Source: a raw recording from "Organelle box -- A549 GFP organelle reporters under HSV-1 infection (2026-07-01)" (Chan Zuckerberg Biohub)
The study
Live A549 human lung adenocarcinoma cells, each well carrying one GFP-tagged organelle marker, were left uninfected or given mCherry-tagged herpes simplex virus 1 (HSV-1) at MOI 3 and imaged on a spinning-disk confocal.

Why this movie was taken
It is one of 16 fields from infected well B3 with this marker; 9 fields from well A3 are uninfected controls. Fields of one well may overlap and are not independent replicates. The field was not chosen for what it shows and may be uneventful. Top left: GFP-tagged SLC3A2, a plasma membrane marker (the archive's maximum projection, which may not span the full cell depth). Top right: label-free phase, one plane. Bottom left: the virus's mCherry, which fills infected cells, one plane. Bottom right: Hoechst (DNA), one plane. There are 7 frames, at 0, 3, 6, 9, 12, 15 and 18 h after virus was added; 0.351 µm per pixel. Cells can move, divide or detach unseen between frames. Contrast is fixed, with gamma 0.7 for fluorescence; the brightest parts can saturate. Bleaching, drift and focus are uncorrected.

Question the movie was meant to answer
What, if anything, changes in the plasma-membrane marker, cell shape, nuclei and viral mCherry signal over 18 h after virus is added, and when?

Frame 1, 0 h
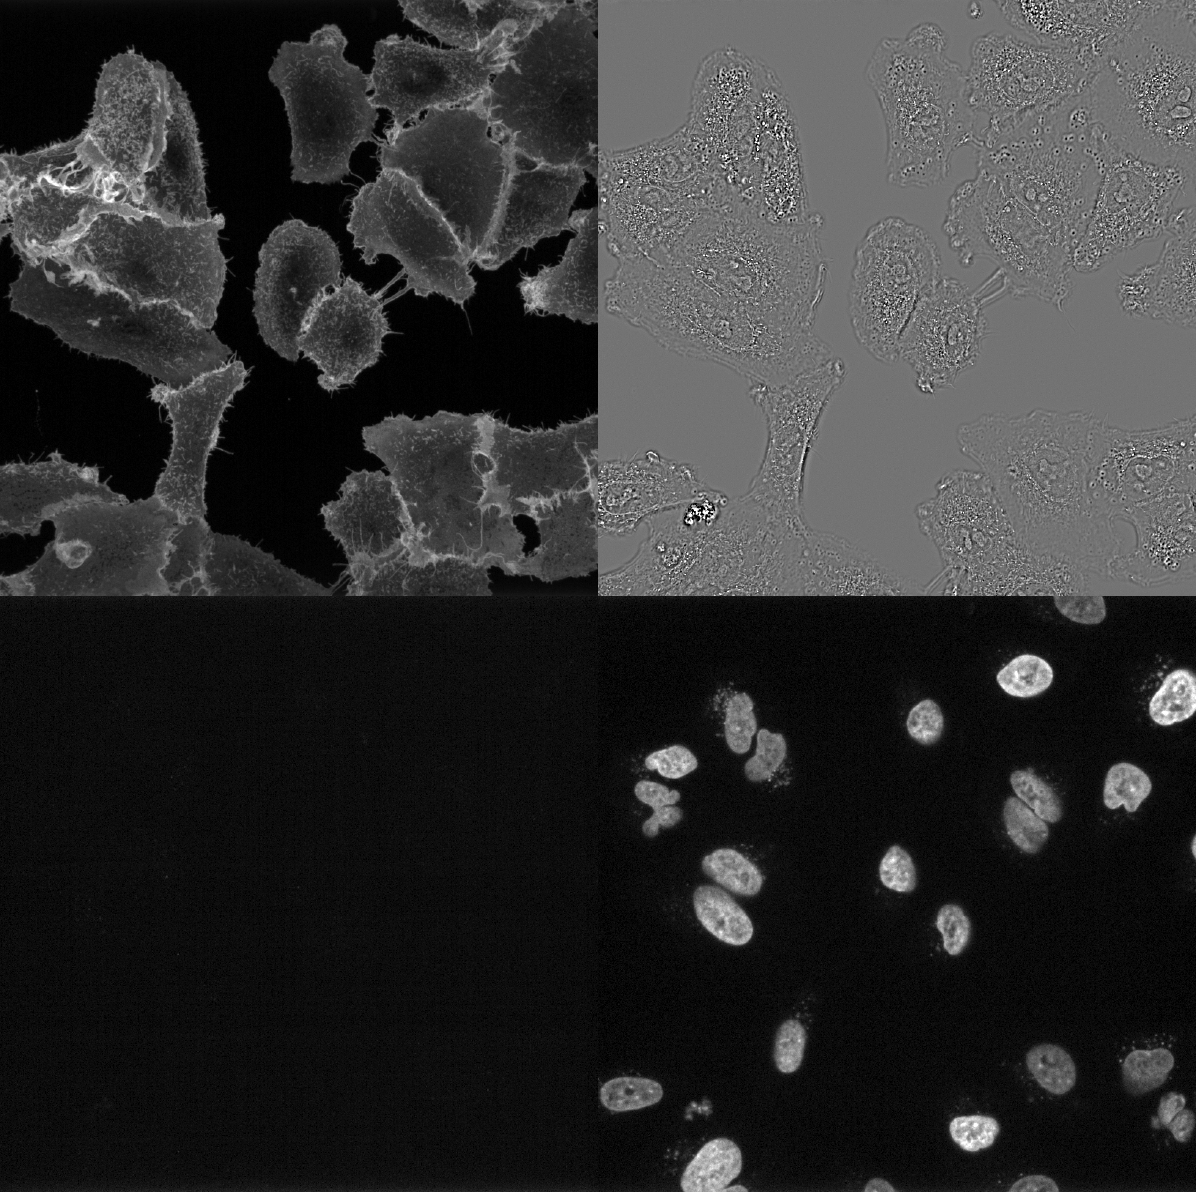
A549 cells are epithelial-like lung tumour cells that spread flat and grow in islands. Their tagged protein, SLC3A2 (CD98 heavy chain), is known to carry amino acid transporters such as LAT1 to the cell surface and to bind integrin β subunits, so it reports both the membrane's outline and the supply of a surface protein. HSV-1 typically fuses with the plasma membrane or an endosome, sends its capsid along microtubules to a nuclear pore, and then transcribes and replicates its DNA in the nucleus. The experiment asks how the surface, shape and nuclei of the cells respond as that programme runs; mCherry will report viral gene expression.

At 0 h the cells look uninfected. They are well spread and adherent, and SLC3A2 coats the whole surface, including short protrusions and thin fibres at free edges. It is brighter where neighbours meet, probably because membranes fold or overlap there in the projection. Nuclei are mostly smooth ovals with textured chromatin and dark areas that are probably nucleoli; a few are lobed or indented, so irregular nuclei precede any viral effect. Faint Hoechst specks beside some nuclei may be dye in vesicles or mitochondrial DNA. No cell shows mCherry, as expected before viral genes can be expressed, so this doesn't tell us which cells have bound virus.

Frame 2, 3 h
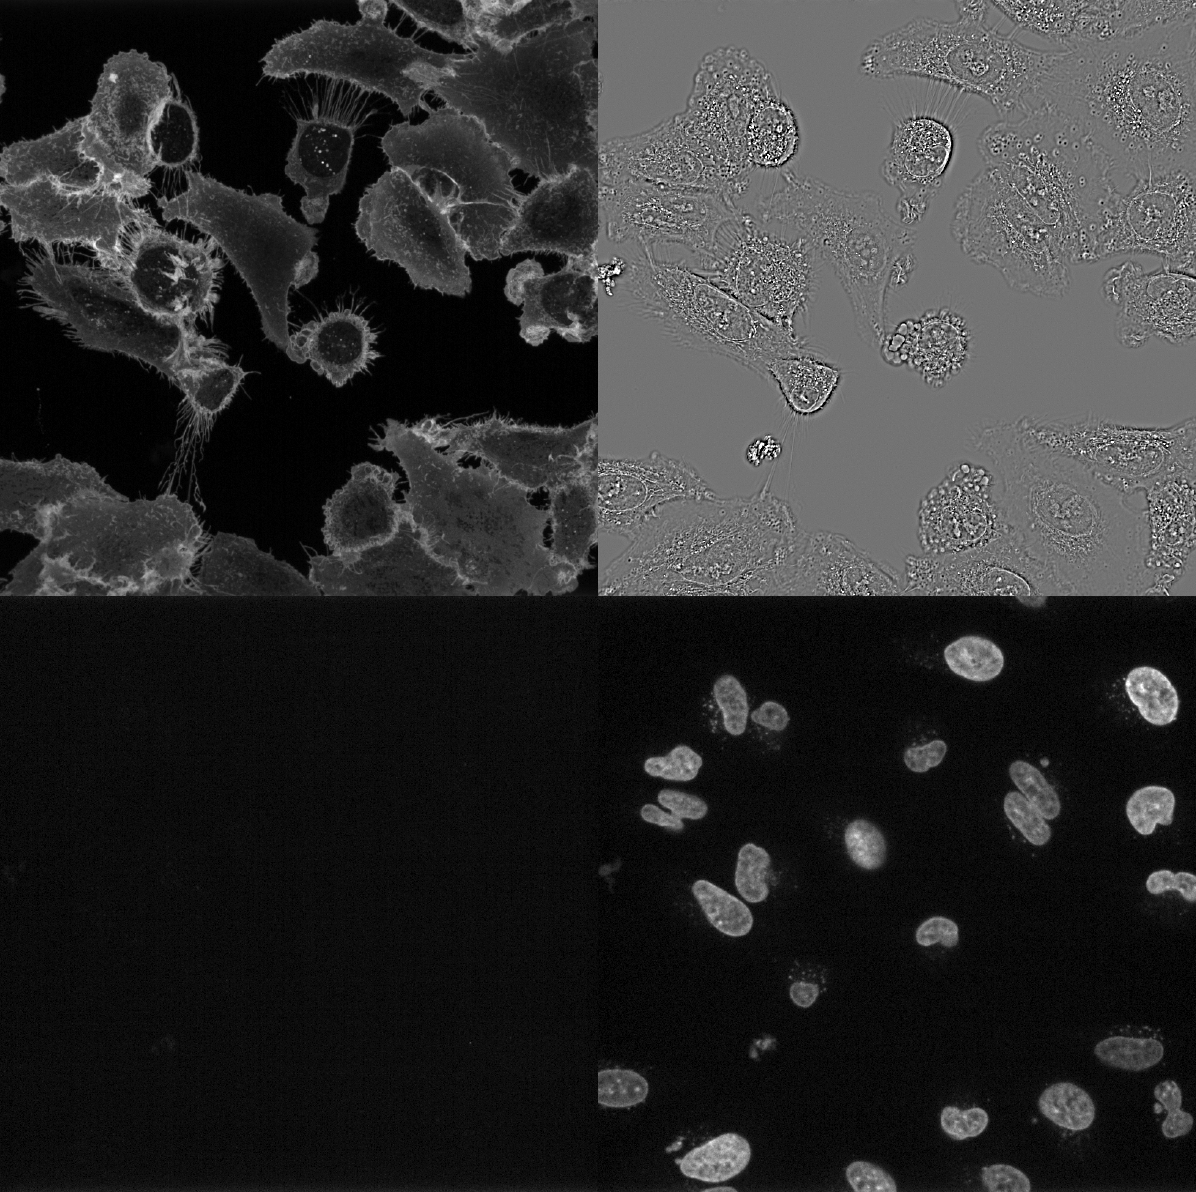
Some cells are pulling in their edges while their neighbours stay flat, so the response is uneven and comes before any detectable mCherry. At least five cells, including the once-elongated one below the left island, are now compact. They trail thin SLC3A2-coated fibres, which are probably retraction fibres left where adhesions held as actomyosin pulled the cell body in. A few also have blebbed edges. Several contain bright SLC3A2 spots that could be endocytosed protein or folded surface seen through the projection.

Their nuclei are mostly small or indented, as expected when a cell loses the tension that flattens its nucleus, though a thicker cell may also be cut at a different level. None shows condensed mitotic chromosomes, so rounding for division is unlikely.

Infection is a plausible cause, because mCherry needs time to accumulate and mature. Three uninfected fields support it modestly: their cells spread over more of the substrate between 0 and 3 h, while here coverage stays at about 63%, and their few newly rounded cells mostly carry bright, condensed DNA. Compact, blebbed cells do occur there too, so ordinary motility or stress isn't excluded for any single cell. Elsewhere, spread cells have migrated and rearranged, and SLC3A2 still outlines them.

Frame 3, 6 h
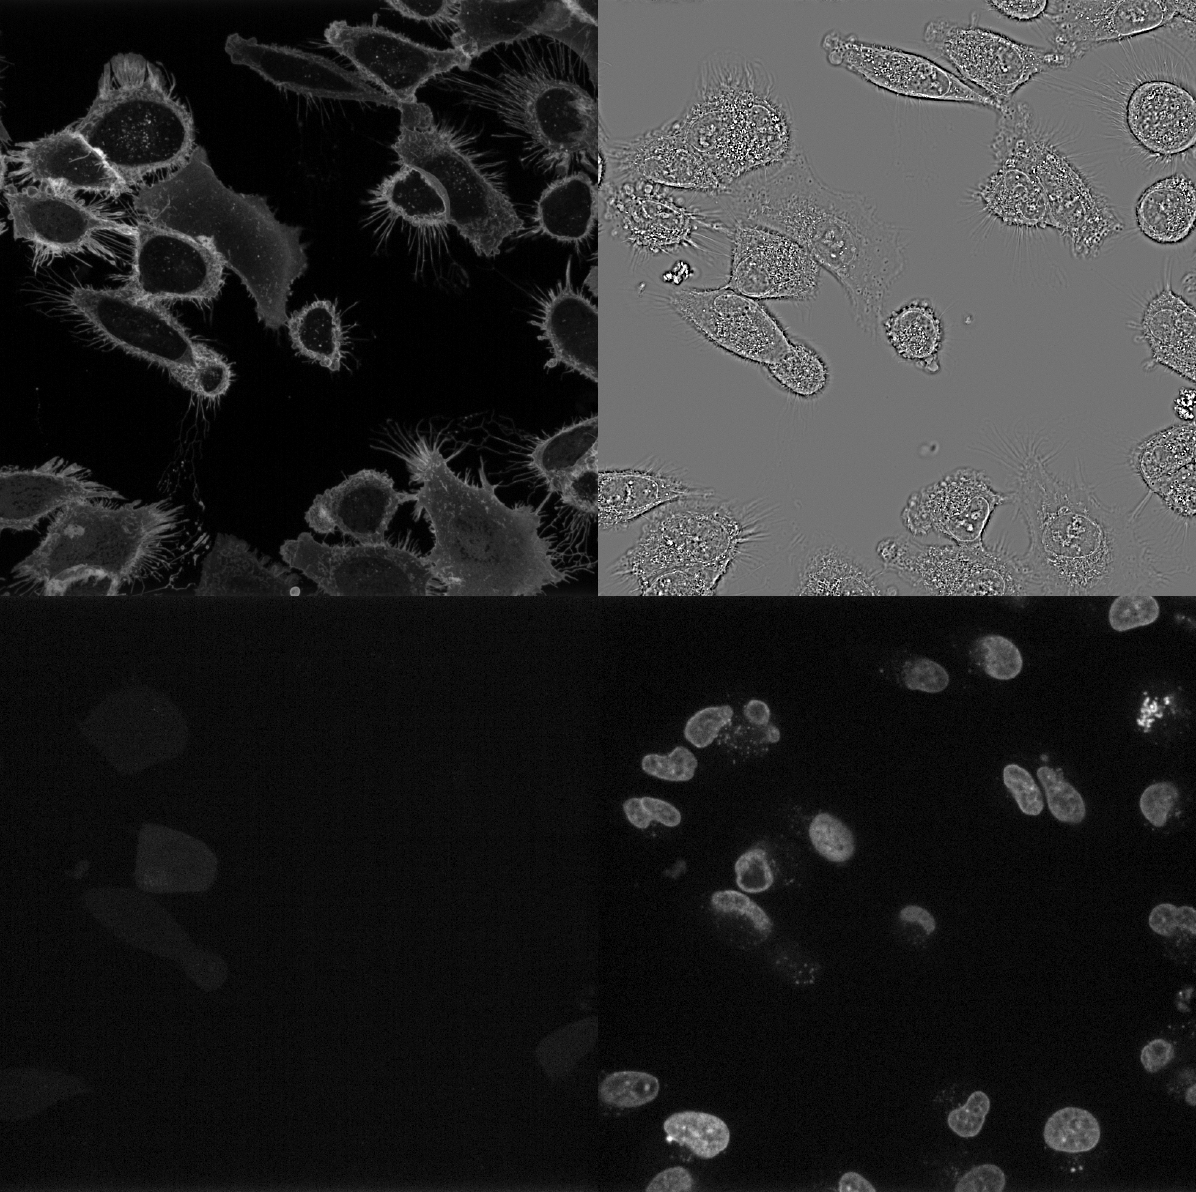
Viral gene expression is now detectable, and contraction has spread through most of the field. At least five cells show faint mCherry, including the one that had rounded beside the left island by 3 h. This strengthens the case that its early rounding was infection-driven, but several compact cells still lack signal, so shape and reporter don't match one to one. The large mCherry-negative cell beside it stays flat.

Cells that were spread at 3 h have narrowed and thickened, leaving SLC3A2-coated retraction fibres, some broken off on the substrate. Probably adhesions are failing against actomyosin tension. Coverage of the substrate falls from 63% to 45%, while three uninfected fields keep spreading, so the retreat belongs to the infected well. SLC3A2 still lines the surface; dark cell centres probably mean the upper membrane lies outside the projection. Its mean signal over cell-covered area is also down by about a third since 0 h, which uninfected cells don't show, so bleaching alone is unlikely, though cell thickness may contribute.

Chromatin forms a ring in the early-rounded cell and crescents in two others. Growing viral replication compartments could displace it this way, though one optical plane can't exclude folded nuclei. One mCherry-negative round cell has clumped, bright DNA, probably mitotic, though fragmentation is possible.

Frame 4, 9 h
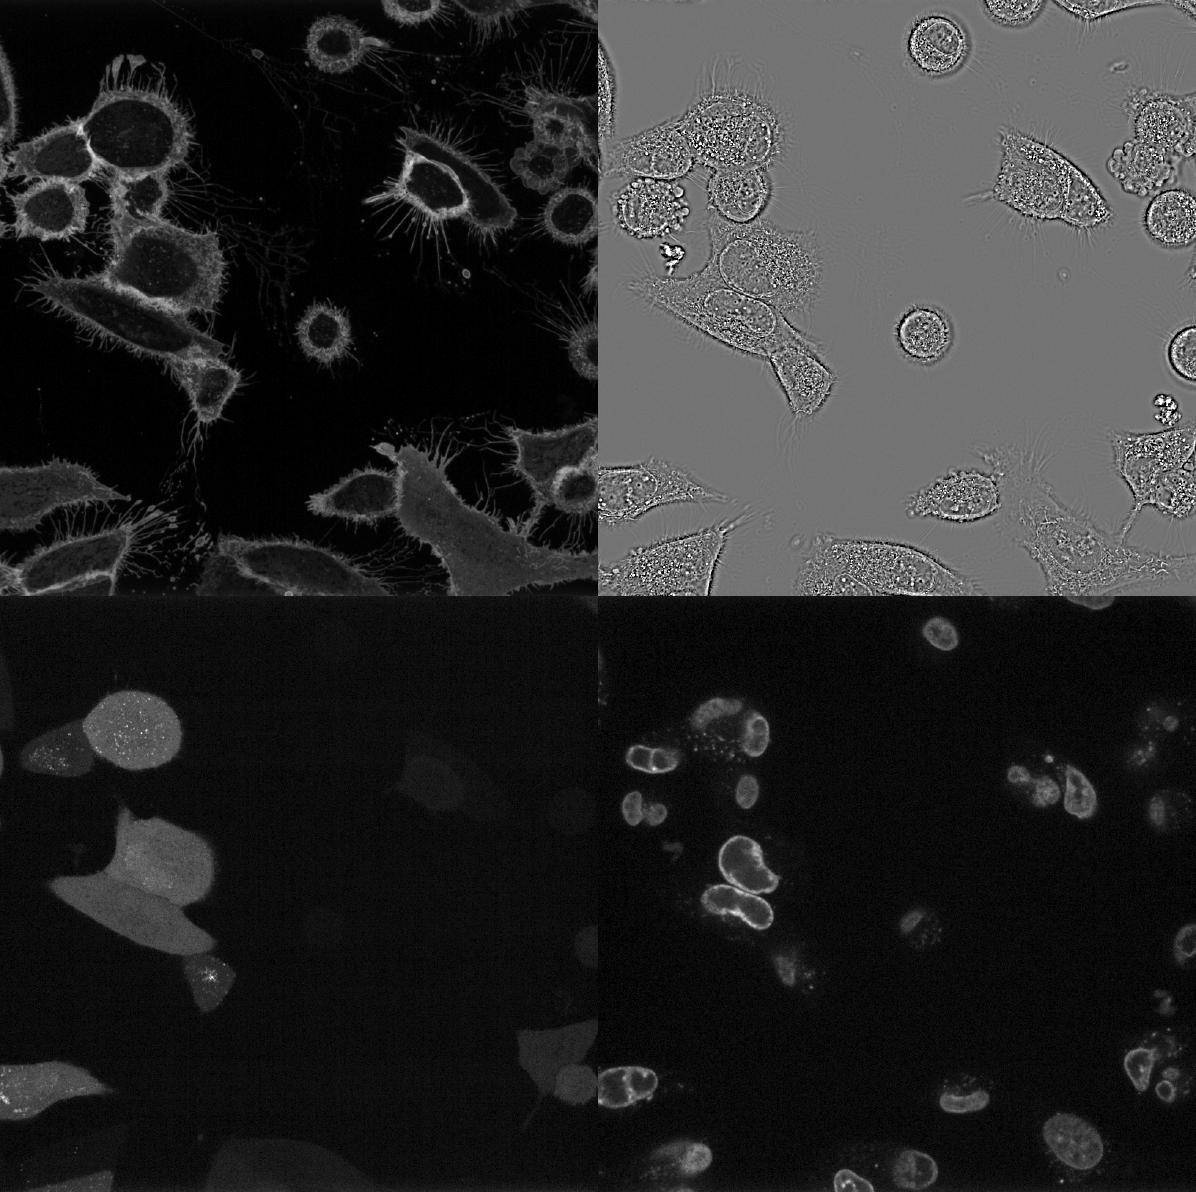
Viral gene expression is rising steeply, but at very different rates between cells. About eight cells now carry clear mCherry, brightest in the large round cell, the early-rounded cell and its elongated neighbour, and a spread cell at the lower left, while several others are only just detectable. Differences in virus dose or cell state could set this timing; in other work, onset of HSV-1 expression varied by more than 3 h between cells (PMC5671993). mCherry puncta in some cells may be aggregates or lysosomal reporter.

The two adjacent bright cells, the large round cell's left neighbour and the lower-left cell now have Hoechst confined to a thin rim. This strengthens the case that viral replication compartments are filling the nucleus and pushing host chromatin outward. The pair's nuclei, shrunken at 6 h, are back near their 0 h area, so renewed spreading may have flattened them as well.

Both cells, and the small cell below them, have spread again, so rounding is partly reversible and doesn't simply track viral expression. The large flat cell has left its place, leaving SLC3A2-coated fibres; it probably became the mCherry-negative round cell nearby. Another mCherry-negative cell stays flat at the lower right.

Where DNA was clumped at 6 h there are now blebbing cells holding small, separate DNA bodies. Faulty division into daughters with micronuclei would explain this, and apoptosis remains possible. SLC3A2 still coats the surface.

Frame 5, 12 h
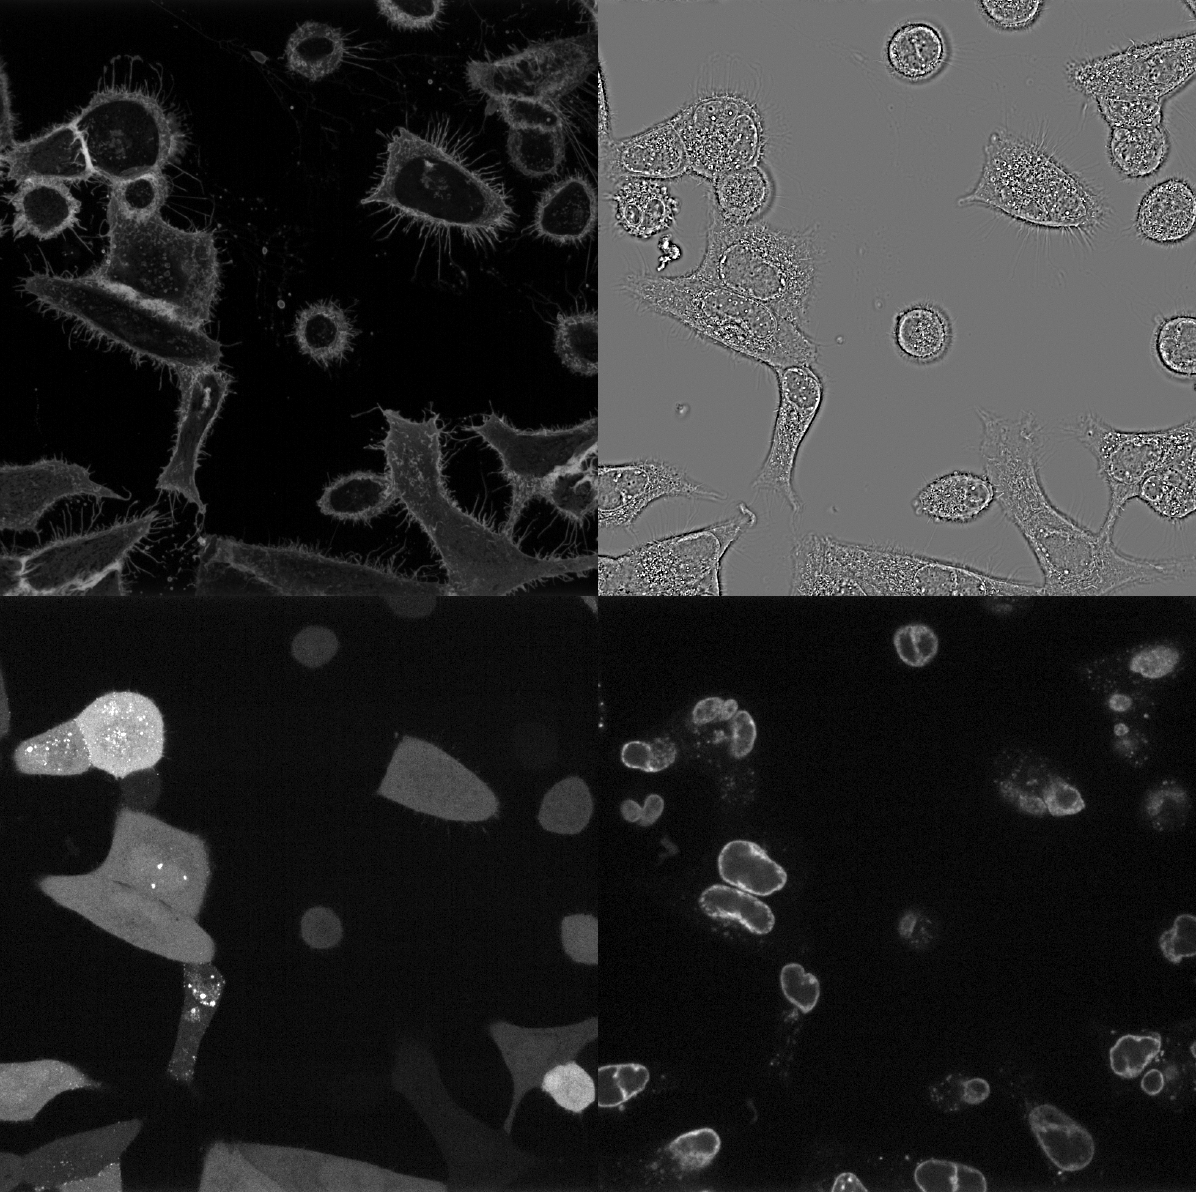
Viral gene expression has spread to most cells here. Round cells that were barely detectable at 9 h now carry clear mCherry, and the flat lower-right cell has a faint signal, so it was lagging rather than spared. The big round cell brightens about threefold, its left neighbour and the small round one at the lower right about fivefold or more, while the early pair gains less than twofold.

Nuclei follow the same path: the top round cell's nucleus has enlarged to a rim with a central bar, and the flat cell's has grown and lost texture inside. Replication compartments are probably displacing chromatin in both.

The small cell below the pair has elongated and its chromatin is now a rim, so its weak mCherry doesn't mean its nucleus was spared. Its bright mCherry clusters lie near internal SLC3A2, suggesting endolysosomes. Three puncta in the early-rounded cell overlie its nucleus and may be aggregates. That cell also shows small SLC3A2-edged rings, probably swollen endocytic compartments or folds of the upper surface.

Two cells at the upper right now share one outline, with SLC3A2 remnants inside. Their mCherry differed about threefold at 9 h and is now nearly equal, as expected if viral glycoproteins had fused them and their cytoplasm mixed, though overlap remains possible.

The blebbed group there has smoothed into attached cells with several small nuclei. That argues against apoptosis and fits faulty division, unless neighbours replaced it. SLC3A2 still lines cell surfaces.

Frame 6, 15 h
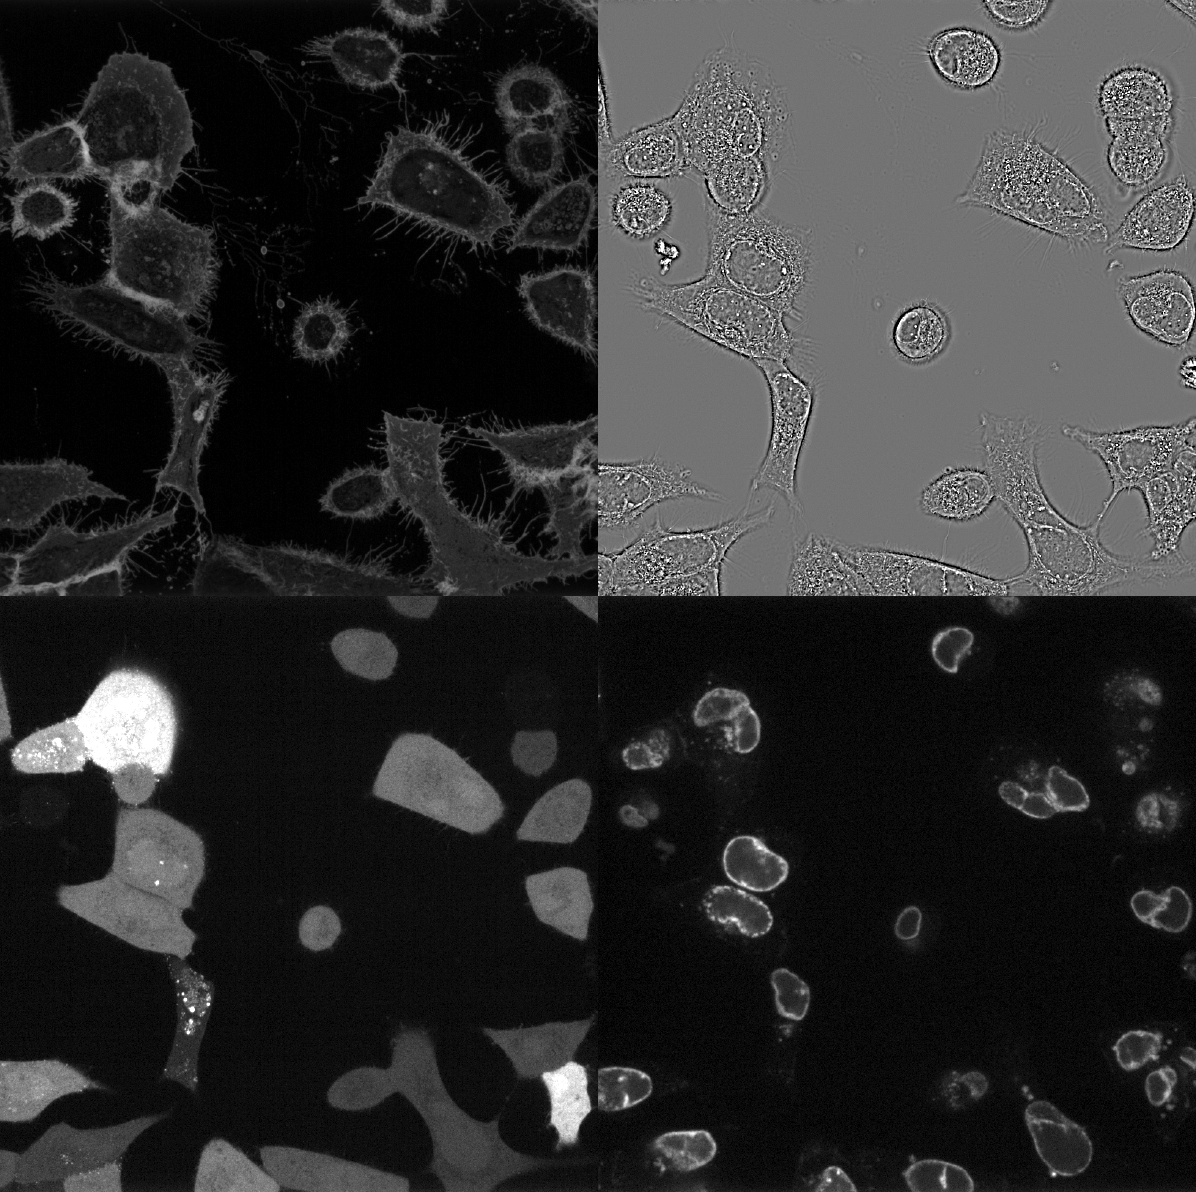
Viral expression is still climbing in late starters and has slowed in the early pair. The big upper cell reaches the display limit, its left neighbour and the small bright one at the lower right approach it, while the early pair gains roughly 10 to 50 per cent; synthesis may be slowing there, though bleaching could contribute.

Rounding again looks like a passing stage. The big cell, the topmost round cell and two at the right edge have flattened while gaining mCherry, but the small central cell brightens and stays round. At the upper right, a spread cell with barely any mCherry has just rounded, so contraction can still precede strong expression.

One of the flattening right-edge cells is now full of SLC3A2-edged rings about 2 µm across. The uninfected fields examined show no such rings, so infection probably swells endocytic or other surface-derived compartments here, although vesicle identity isn't shown.

Host chromatin is now a rim in most visible nuclei. It is beaded in the elongated cell of the pair, probably as replication compartments press it against the envelope.

The large angular cell on the right keeps one outline, near-even mCherry and several nuclear lobes, consistent with fusion or one lobed nucleus. The oval cell touching the flat one now matches its mCherry, but SLC3A2 still separates them, so fusion isn't established.

